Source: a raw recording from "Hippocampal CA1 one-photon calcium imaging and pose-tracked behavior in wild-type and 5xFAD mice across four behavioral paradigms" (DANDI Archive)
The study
A collection of 201 sessions from 47 mice in open-field and contextual fear tasks, made for asking how CA1 cells represent place, movement, objects and context across days, genotypes and treatments.

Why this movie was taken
It is one routine recording of many, not chosen for its content. Wild-type male mouse H31, 8 months old, freely explores a 44 x 44 cm arena with four fixed objects, day 2 of 4; no drug is listed. Dorsal CA1 is filmed through a GRIN lens with a head-mounted miniscope; GCaMP6s brightens as calcium rises in active neurons. Left: fluorescence at fixed contrast. Right: local dF/F above each pixel's 30th percentile, diffuse background removed, black 0 to white +57%; field-wide changes show only on the left. The clip is 59.52 s (169 frames, about 0.35 s apart), starting 486 s into the session; 2.53 µm per pixel. Seven raw frames are averaged per frame, so fast changes are blurred; compression leaves blocky texture; rigid motion was corrected, bleaching was not. Behaviour is not visible. Scored: at object 1 at 19.9-20.6, 51.8-52.6 and 55.2-55.9 s; rearing at 1.7-3.3, 10.1-11.4, 12.9-13.9, 35.3-35.9 and 52.5-54.2 s; fastest at about 36-40 and 44-46 s.

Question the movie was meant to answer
Which places in the CA1 field change in fluorescence, when, and does this vary with the mouse's movement, position, rearing or object visits?

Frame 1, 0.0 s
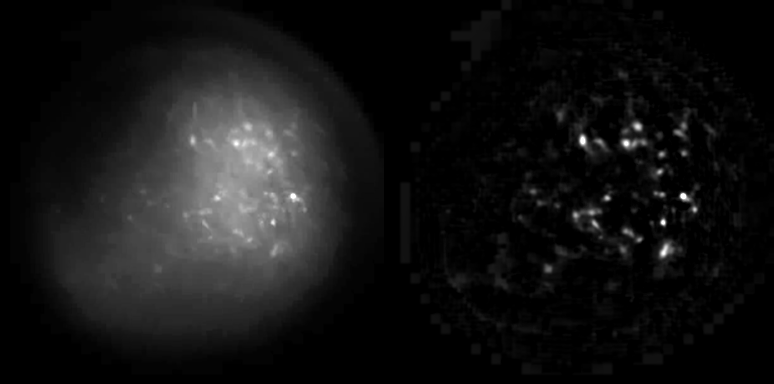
Dorsal CA1 is a thin sheet of pyramidal cells, with interneurons scattered among them. Pyramidal cells combine input from CA3 and entorhinal cortex, and in other recordings many of them fire as place cells, in short bursts when the animal crosses one part of an arena. Each burst opens voltage-gated calcium channels, and GCaMP6s brightens within a few hundred milliseconds, then fades over a second or more as calcium is pumped out and the sensor releases it. A bright cell therefore reports recent firing rather than spikes at that instant. The recording asks whether such transients follow place, movement, rearing or visits to object 1.

At the start, a sparse subset of cells is already above its own baseline. Several dozen separate foci, many about 20 µm across and so the size of cell bodies, stand out in dF/F, while most of the field is quiet. Active cells lie interspersed among silent ones, mainly in the better-labelled or better-focused half of the field. The curved, elongated signals are probably processes or overlapping cells. The broad glow is mostly out-of-focus neuropil and baseline fluorescence. No rearing or object visit is scored yet, and one frame cannot tell rising transients from decaying ones.

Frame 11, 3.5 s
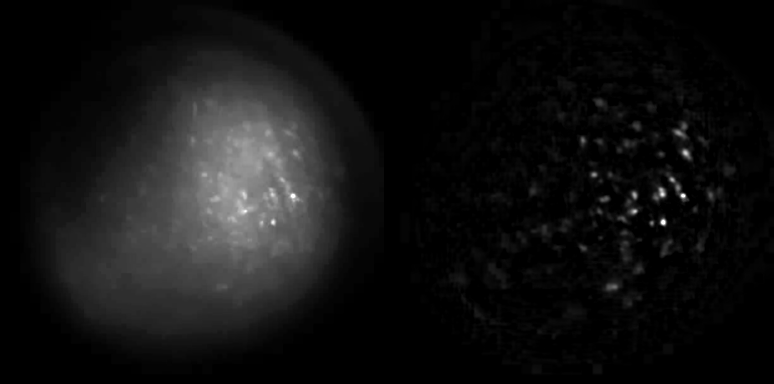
CA1 is changing which cells are active, with different cells on separate time courses. Several cells bright at the start lose calcium signal over 3.5 s, including the row along the upper part of the labelled area and the elongated signal near its lower edge. The first of these fade from about 0.7 s and are at half their signal by 1.5-2.8 s, one after another, as expected of bursts that ended at different times. Meanwhile one cell on the outer flank brightens by 0.4 s, further cells there and a close neighbour of a brighter cell by 2.1 s, and a small central cluster by 3.5 s. That brighter cell gains signal itself from 1.1 to 2.5 s and then starts to dim, so it probably fired a new burst, while another outer-flank cell holds its signal throughout and is probably firing repeatedly.

Rearing is scored at 1.7-3.3 s, but the first recruitment precedes it, so rearing alone cannot explain the turnover; changing position or orientation could contribute. Fluorescence across the whole field slips by about 5% as the mouse comes down while fine detail stays sharp, which argues against a loss of focus.

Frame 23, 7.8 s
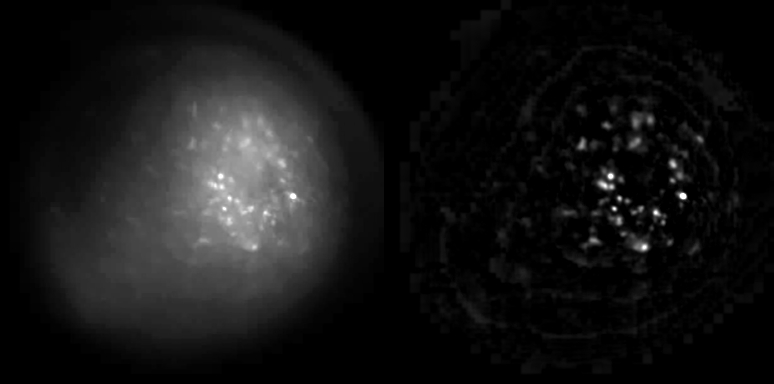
CA1 passes activity through a succession of small cell groups, with no rearing or object visit scored. An outer-flank cell peaks by 4.3 s and fades over about 3 s, as expected of one burst followed by slow calcium clearance. By 5.0 s a central cell has switched on abruptly, and an oblique row of neighbours strengthens, then weakens by 7.1 s. Another outer-flank cell, bright since the start, stays near the display maximum throughout, so it is probably firing repeatedly. The cell that gained signal during the rear now declines steadily, suggesting its firing has stopped or slowed.

By 7.8 s a different set is bright, including upper cells, a cluster beside the central cell and a lower-edge cell. Fresh input as the mouse reaches the wall could recruit them. Fluorescence across the whole field rises by about 6% at the same moment, drawing faint concentric arcs in dF/F, so a diffuse neuropil or illumination change accompanies the switch. The staggered changes before that fit place-like firing, which would need position data to test.

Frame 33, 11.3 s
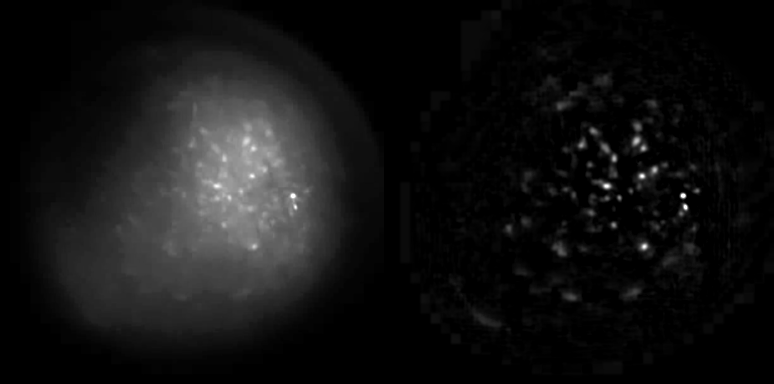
CA1 again hands activity from one sparse set of cells to another, and most of the switch comes before the mouse rears. By 8.5 s about a dozen sites have switched on within roughly a second, among them an upper cell that jumps from weak signal to near the display maximum and the lower-edge cell. The lower-edge cell dims from about 9.2 s, while the upper cell holds until 9.9 s and drops only during the rear, as expected when bursts end at different times and calcium is cleared. The central group active at 7.8 s mostly fades by 9.6 s, while a neighbouring cell stays on.

On the outer flank, one cell stays bright throughout, probably through repeated firing. A cell about 45 µm away lights up at 8.1 s and fades over 2-3 s, and another, only about 30 µm away, switches on at 9.6 s and stays bright, so close cells follow different time courses.

Rearing is scored from 10.1 s, and few new cells appear with it. By 11.3 s an oblique central pair and an upper chain are clearer, perhaps reflecting new input during the rear, while fluorescence across the field falls by about 6% as the rear ends.

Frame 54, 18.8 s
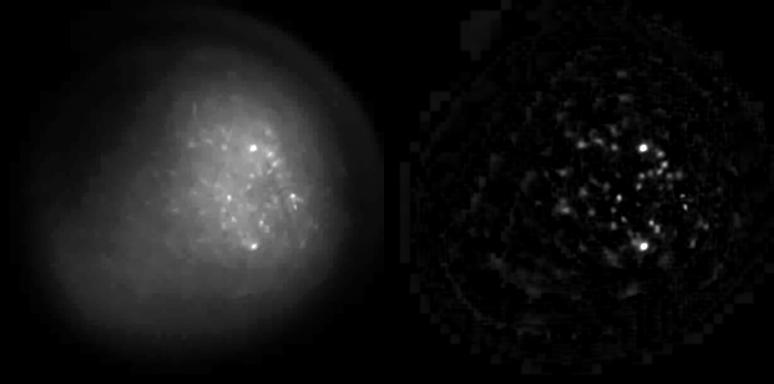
CA1 keeps replacing its active set, but now well-separated cells return to activity together. The lower-edge cell fires again at 11.7 s, stays strong to about 14.5 s, fades to a faint signal by 17.7 s, then is bright again at 18.8 s. An upper cell about 250 µm away, beside the one active earlier, follows: bright at 12.8-13.8 s, nearly lost at 17.7 s and strongly bright at 18.4-18.8 s. A central cell roughly 140 µm from both joins them at 13.5-14.9 s and begins to brighten at 18.8 s. Such repeated joint returns imply new bursts and suggest shared input. Rearing is not required: the first rises precede the rear at 12.9 s, and the second come with none scored. They also precede the object 1 visit at 19.9 s, so approach is possible but untested.

Between these bursts, outer-flank cells light up by 12.0-12.8 s and fade, an upper-outer cluster appears by 14.9 s, and a cell nearer the lower flank jumps at 15.6 s and stays bright for about 2 s. One of the long-active flank cells dims from about 13 s, the other after 15 s, so their firing has probably slowed. Fluorescence across the field rises about 12% around the rear, which draws the rim contours at 13.8 s.

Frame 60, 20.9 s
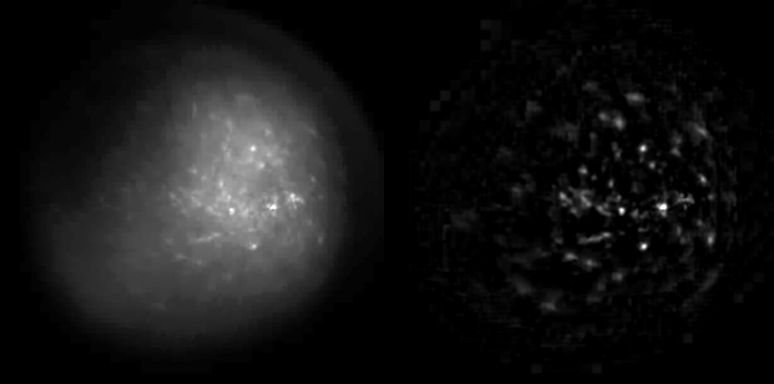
CA1 hands activity to a new set of cells around the object 1 visit (19.9-20.6 s). The upper and lower-edge cells that returned together at 18.8 s now dim together, the upper one slightly earlier, and both remain visible at 20.9 s. This gradual fade fits firing that has slowed while calcium is cleared. The central cell that fired with them before peaks at 19.1 s and fades too, which strengthens the case for shared input, but their peak came before contact, so they are not simply reporting it.

A cell just inside the outer flank emerges at 20.2 s and nears the display maximum by 20.5 s, which suggests a fresh burst during the visit. A different central cell, about 30 µm from the fading one, also brightens by 20.5 s. One visit cannot separate object, place or movement coding.

An elongated signal, possibly a process or neighbouring cells, strengthens from 19.8 s, alongside diffuse upper patches. Overall brightness rises only about 4% and fine detail stays sharp, so these broader changes are not clearly optical and their origin stays open.

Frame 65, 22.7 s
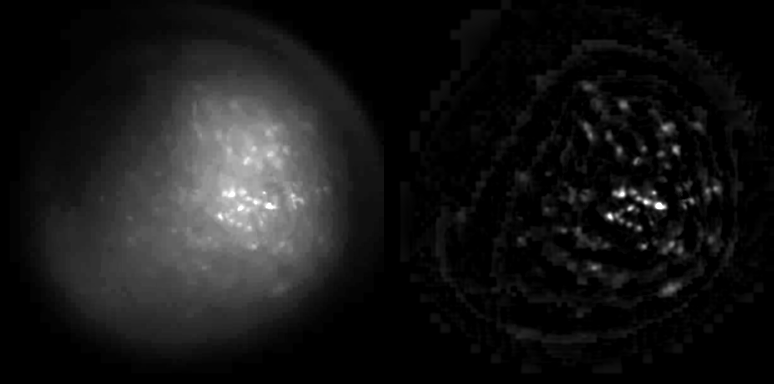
CA1 first quiets, then abruptly recruits a dense cluster of cells. After the object visit, the upper and lower-edge cells and the cell just inside the outer flank keep dimming until about 22.0 s, as expected when firing slows and calcium clears. One central cell then brightens by 22.3 s, along with cells in the upper-outer area, and by 22.7 s about a dozen closely spaced central cells are bright in two irregular rows. The site just inside the outer flank brightens again, so that cell or an immediate neighbour has probably fired.

This near-synchronous rise comes with no rear or object visit scored, as the mouse, in the centre zone since 21.0 s, slows from about 8 to 1 cm/s. It suggests strong shared input, perhaps place-driven or a population burst during the pause. In other work such ensembles form within ripples and also outside them, at rest and on the move [PMC12517686], so these signals cannot tell them apart. Fluorescence across the whole field jumps by about 13% in the same 0.7 s, drawing concentric contours. Fine detail keeps its contrast, so refocusing alone is unlikely; diffuse neuropil activity or a change in illumination could add to the rise. Whether the new signals decay like calcium will help decide.

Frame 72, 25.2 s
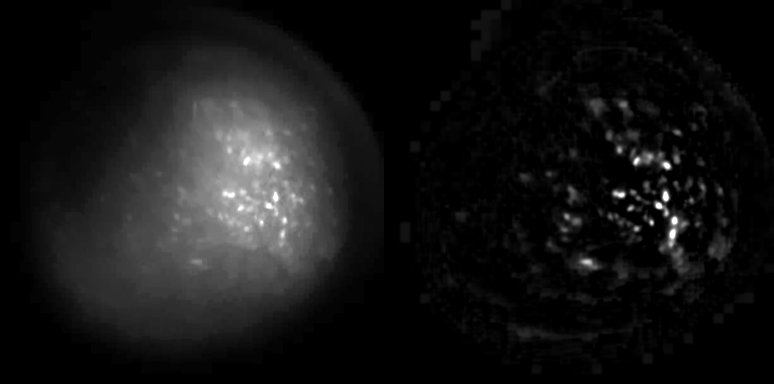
CA1 keeps much of the recently recruited central cluster active while adding cells one after another. Part of the lower row fades by 24.1 s, but the upper row dims more slowly and several of its cells remain bright at 25.2 s. This uneven decline, in cells that hold their positions, supports real calcium transients in the cluster. Fluorescence across the field also sinks back by roughly 10% from its 22.7 s peak, far more slowly than it rose.

From the end of the upper row, two further cells brighten by 23.4 s and another by 24.8 s, spanning about 80 µm. Activity probably is not spreading from cell to cell, since CA1 pyramidal cells connect only weakly with one another [PMC13742412]; changing inputs could recruit them in turn. Upper cells also switch on at 24.4-24.8 s, and another joins near the row's end at 25.2 s, so recruitment has no single direction. No rear or object visit is scored, so neither explains this sequence, and the mouse moves slowly, so fast running cannot explain it either.

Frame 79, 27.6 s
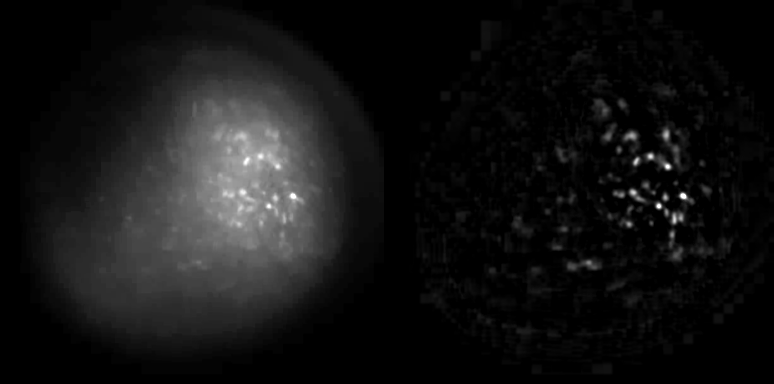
CA1 continues its handover cell by cell, with no rear or object visit scored. An isolated cell at the lower margin, about 150 µm from the lower-edge cell that fired earlier, peaks around 25.5 s and dims over the next 2 s, while an elongated pair near the outer flank also fades, its lower member first. These unequal, gradual declines fit separate bursts ending and calcium being cleared.

As they wane, an upper cell brightens by 25.9 s, peaks near 26.2-26.6 s and fades again, a compact transient suggesting a short burst. By 26.2 s, the middle cell of the nearby upper chain and a central cell beside the older row have also strengthened. At 27.6 s an outer-flank cell jumps to near the display maximum within one frame. It is the same cell that stayed bright for the first 13 s of the movie, so a cell can leave the active set for several seconds and return.

A cell near that flank cell and one at the end of the upper chain stay bright and in place, so a field shift cannot easily explain the turnover; both are probably still firing. Changing location-related input is plausible, as the mouse leaves the centre zone at 27.1 s, but needs position data.

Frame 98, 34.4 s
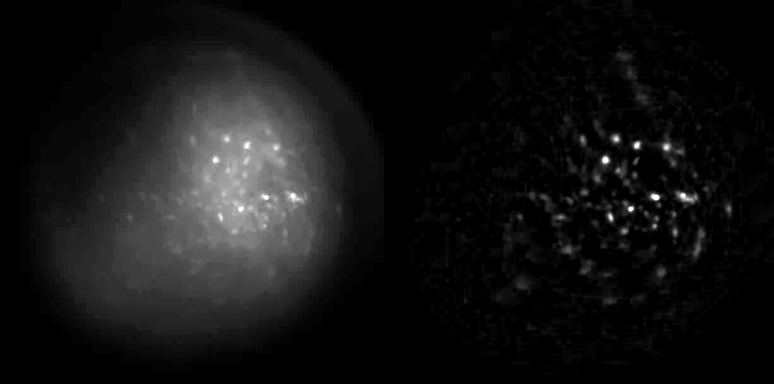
CA1 passes through a lull, then recruits a new, scattered set of cells. Most of the upper row and central cells fade between 28.7 and 31.2 s, consistent with bursts ending and calcium clearing, and fluorescence across the field falls by about 15% while the mouse barely moves (about 1 cm/s). A cell near the outer flank peaks around 28.7-29.8 s before dimming, while its bright neighbour, back since 27.6 s, persists for the whole interval and is probably firing repeatedly. A small elongated upper cell strengthens by 30.8 s even as others fade, so the quieting is not uniform.

An upper cell and a cell inward of the outer flank become bright by 33.3 s and remain on. Three more upper cells join at 34.0 s, and two central cells brighten. These compact signals suggest several cells receiving new input within about a second. They precede the rear at 35.3 s and the fast movement from about 36 s, so neither can be the trigger, although preparation or changing position could contribute.

The patchy cluster and curved outer contour at 32.2 s may partly reflect a focus shift, since fine detail softens then.

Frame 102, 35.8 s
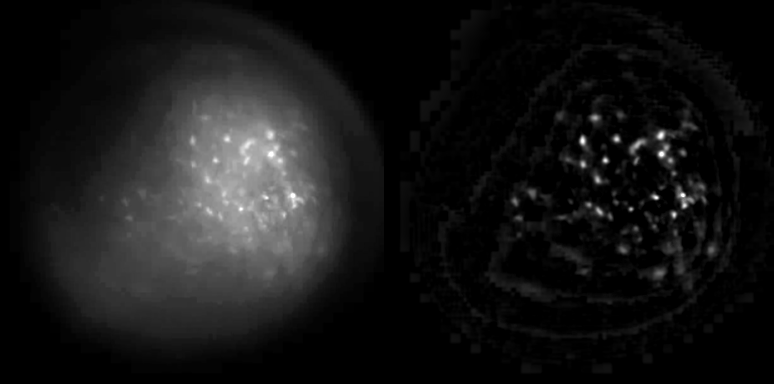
CA1 adds cells to the newly recruited group as its first members dim, and this turnover spans the start of the rear (35.3 s). A small elongated upper cell, faint at 34.4 s, is bright by 34.7 s and stays on, so its rise precedes the rear. The upper cell active since 33.3 s holds until about 35.1 s and then fades, as do two central cells, consistent with bursts ending and calcium clearing. During the rear, two upper-outer cells about 50 µm apart brighten sharply between 35.4 and 35.8 s, and weaker upper and central sites rise with them, which suggests fresh, possibly shared input. Rearing, place or approaching movement could each supply it.

Fluorescence across the whole field rises by about 13% between 34.4 and 35.8 s, most of it in the frame just before the scored rear, and concentric contours appear with it. Fine detail keeps its contrast, so diffuse neuropil activity or a change in light is a better explanation than loss of focus, though one upper spot becoming a curved band shows that local optics may shift. Several bright cells keep their positions, so sideways motion alone cannot explain the turnover. The new pair's later decay would be the better test of real transients.

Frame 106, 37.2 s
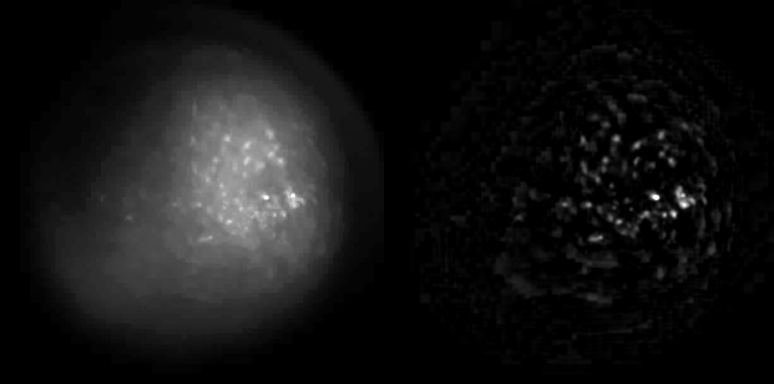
CA1 hands activity from the cells lit around the rear to a smaller set nearer the outer flank as the mouse starts its fast movement (about 36 s). The upper-outer pair stays bright until 36.1 s, then fades in place to a weak signal by 37.2 s, the lower member faster. That unequal decline supports real bursts followed by calcium clearance. Cells in the dimmer half and other upper cells weaken over the same period, as fluorescence across the field drops by about 11% from 35.8 to 36.5 s, so the whole-field rise around the rear was brief.

Against this general dimming, the cell inward of the outer flank that lit at 33.3 s, and had sunk to about half its signal by 36.1 s, regains its full brightness by 36.5 s, a strong new burst. The outer-flank cluster about 90 µm away intensifies only by 37.2 s, so its added input or firing came later, while the flank cell active since 27.6 s stays on. Running or newly entered places could drive these changes. A small elongated lower signal and a faint central arc also emerge by 37.2 s, but the altered texture makes these less certain.

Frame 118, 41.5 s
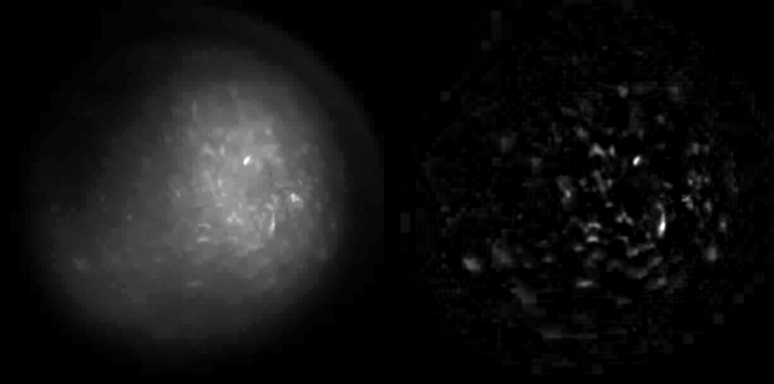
CA1 hands activity from the outer-flank group to new cells as the fast run continues to about 40 s, so running alone does not hold one set active. The cell inward of the flank dims from 37.6 s and is faint by 39.3 s, and the flank cell bright since 27.6 s fades after 39.0 s, as expected when firing slows and calcium clears. At 39.3 s a different cell, roughly 50 µm away from the inward one, flares and then fades over about 2 s, suggesting a short burst.

An upper cell, the small elongated one active before the last recruitment, is weak at 39.3 s, brightens from 40.0 s and is strong from 41.1 s. Its signal outlasts the fast movement, so probably it is still firing, and place or heading could be driving it. A long, thin signal appears at 41.1-41.5 s near the lower flank; it may be a process, or cells stretched by motion.

Many compact spots give way to softer patches and lower arcs from 39.3 s, and a diffuse patch emerges in the dimmer half. Fine detail across the field loses about a tenth of its contrast while overall brightness holds, so a focus shift during running probably accounts for much of that broader change. No rear or object visit is scored.

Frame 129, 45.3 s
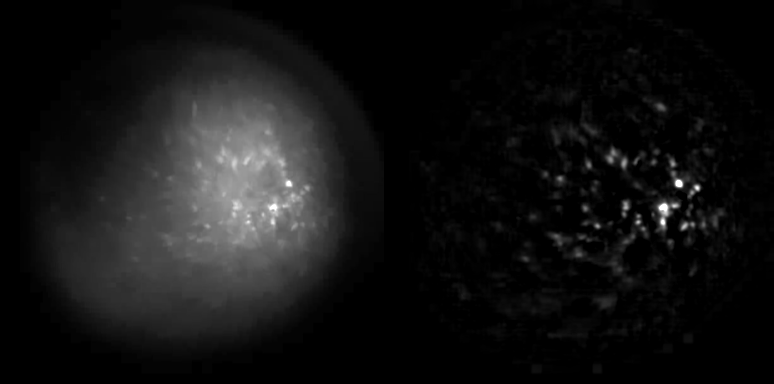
CA1 first recruits an oblique row of cells near the outer flank, then adds two strong neighbours during the second fast movement (44-46 s). As the upper cell from 41.5 s fades gradually, consistent with its firing slowing, a row of compact signals spanning over 200 µm appears by 42.5-42.9 s, brightest at the flank end. These may be separately active cells or one neuron's beaded process. The row appears while the mouse is almost still in a corner (about 1 cm/s), so running cannot have triggered it.

The flank-end cell stays bright through 45.0 s, probably through continued firing, while a more central cell brightens by 43.6 s and soon dims. Two sites about 70 µm apart then jump together by 45.0 s, soon after the mouse leaves the corner, and the flank-end cell weakens as a third site joins by 45.3 s. This suggests fresh, possibly shared input linked to running or place.

The long lower-flank signal shortens to a compact oval by 43.2 s, favouring a cell distorted by motion or focus over a process. Fine detail recovers across the field by 42.5 s, so refocusing probably sharpens many spots, but it cannot readily explain such a selective later rise.

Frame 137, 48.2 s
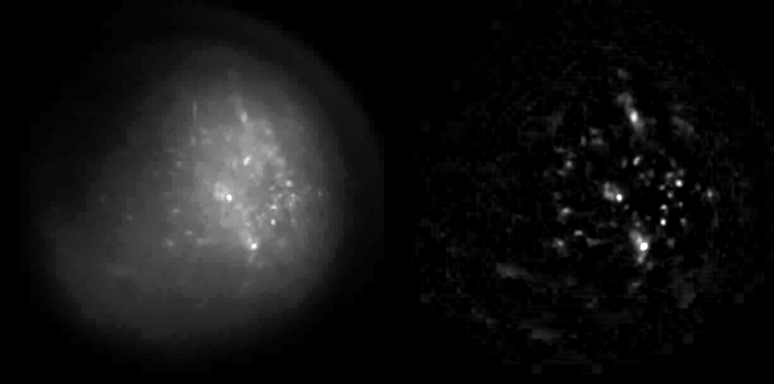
CA1 hands activity from the outer-flank neighbours to three widely separated sites as the mouse's fast movement ends (about 46 s). The two cells that jumped at 45.0 s and the third that followed all stay bright until about 46.4-46.8 s, then dim in place over the next 1.5 s, the outermost fastest, which supports real bursts followed by calcium clearance.

Meanwhile the lower-edge cell that fired in the first 20 s returns as a soft patch by 46.8 s and is near the display maximum by 48.2 s. An elongated upper signal also appears by 46.8 s, wavers, then brightens sharply at 48.2 s, just as a central cell jumps. That central cell is the one that fired with the lower-edge cell at about 13.5 and 19 s, so the two again act together, which strengthens the case that they share input. Slowing or a newly entered place could drive this shared rise, with no rear or object visit scored. Fluorescence across the field rises about 10% at 46.1-47.5 s, with concentric contours, and may lift the early patches, but it has fallen back before the final, selective rise. The soft halos beside the new cells may be out-of-focus neighbours or processes.

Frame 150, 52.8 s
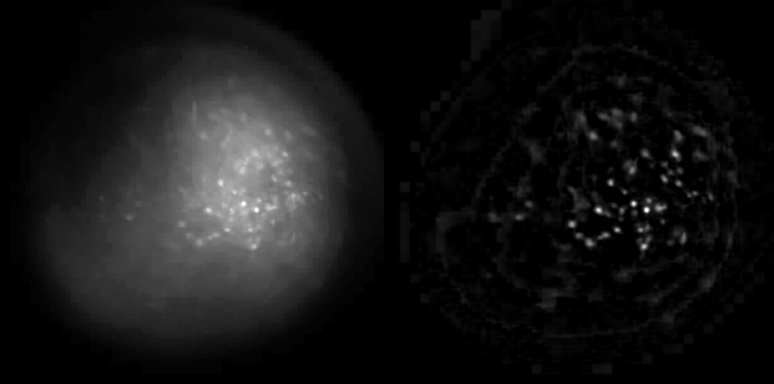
CA1 lets the three separated sites wane at different rates, then recruits new cells before and during the object 1 visit (51.8-52.6 s). The upper signal and the central cell fade steadily from 48.9 s, consistent with bursts ending and calcium clearing. The lower-edge cell stays strong through 51.4 s, so it probably keeps firing, then dims during the visit.

By 50.3 s two cells above it and a compact group near the outer flank light up, more than a second before contact, so approach or place could recruit them but contact cannot. By 51.0-51.4 s elongated signals over 100 µm long appear; they may be processes, though overlapping or defocused cells could look similar.

By 52.8 s, as the rear begins, central cells and a curved row below them are bright. Fluorescence across the field has climbed by more than a tenth since 51.7 s, starting before the rear and drawing strong contours, while fine detail softens only slightly. A diffuse rise and some defocus may therefore inflate the apparent synchrony. The lower-edge cell keeps its position, however, so sideways motion alone is unlikely, and visit and rear overlap too closely to separate.

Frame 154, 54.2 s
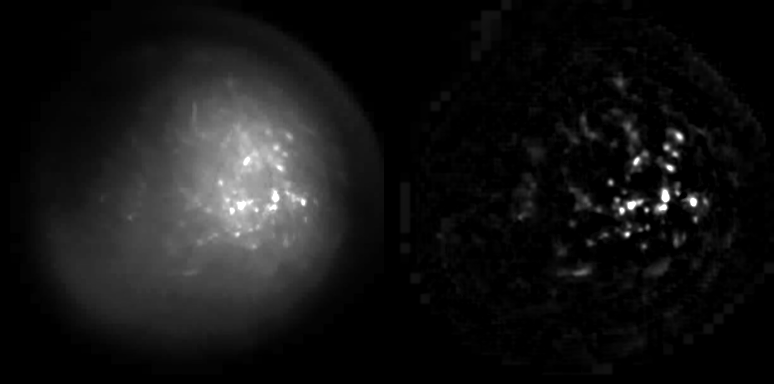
CA1 recruits a strong group of cells late in the rear (52.5-54.2 s). The active set barely changes until 53.1 s. By 53.5 s four separated cells, from the upper centre to the outer flank, have brightened, three sharply, and a central cluster joins them. The outer-flank cell and central cluster keep building to 53.9 s, and a chain of upper-outer cells follows at 54.2 s, along with a close neighbour of the brightest cell.

This stepwise rise within about a second suggests shared excitatory input reaching many cells at slightly different times. Onset well into the rear fits a link with rearing, but place or the just-ended object visit could also drive it. The rear at 35.3 s also brought several new cells, more weakly, and the three earlier rears brought few, so rearing does not reliably produce such a surge.

The previous curved row and one bright central cell fade meanwhile, consistent with calcium clearing. Fluorescence across the field is high through the rear, up about 15% from 51.7 to 53.5 s, and starts to fall by 54.2 s, when the contours vanish. The new cells hold position and keep brightening as that happens, so most of these transients are probably real.

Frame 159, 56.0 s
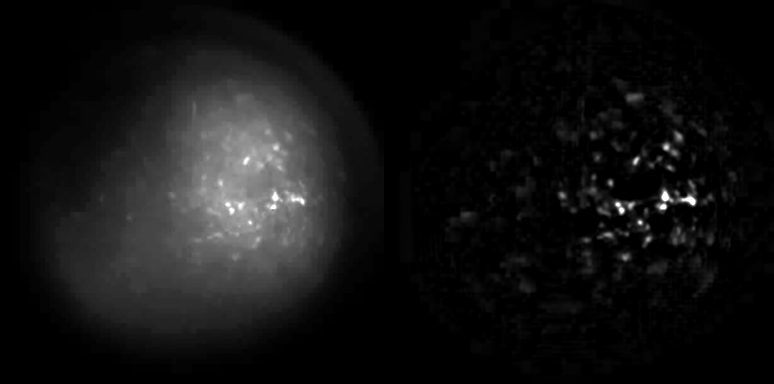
CA1 keeps the core of the surge active after the rear ends at 54.2 s, so rearing is not needed to sustain it. The brightest cell and its lower neighbour stay near the display maximum, probably through continued firing, and the outer-flank signal extends inward by 54.6 s as a close neighbour joins it. The upper-outer chain fades unevenly: its lowest and outermost members dim first, while another brightens at 54.6 s and wanes more slowly. These staggered declines in place fit bursts ending at different times and support the view that most of the surge was real.

By 55.3 s, as the object 1 visit begins (55.2-55.9 s), a cell at the edge of the central cluster, one just below it and another about 100 µm farther down switch on together. The lowest one then dims more. GCaMP6s rises slowly enough that their firing probably began at or just before contact, so approach or place could equally drive it. Softer upper and lower-flank signals fade while fluorescence across the field falls by roughly 7% and fine detail stays sharp, so a waning diffuse signal is likelier there than refocusing.

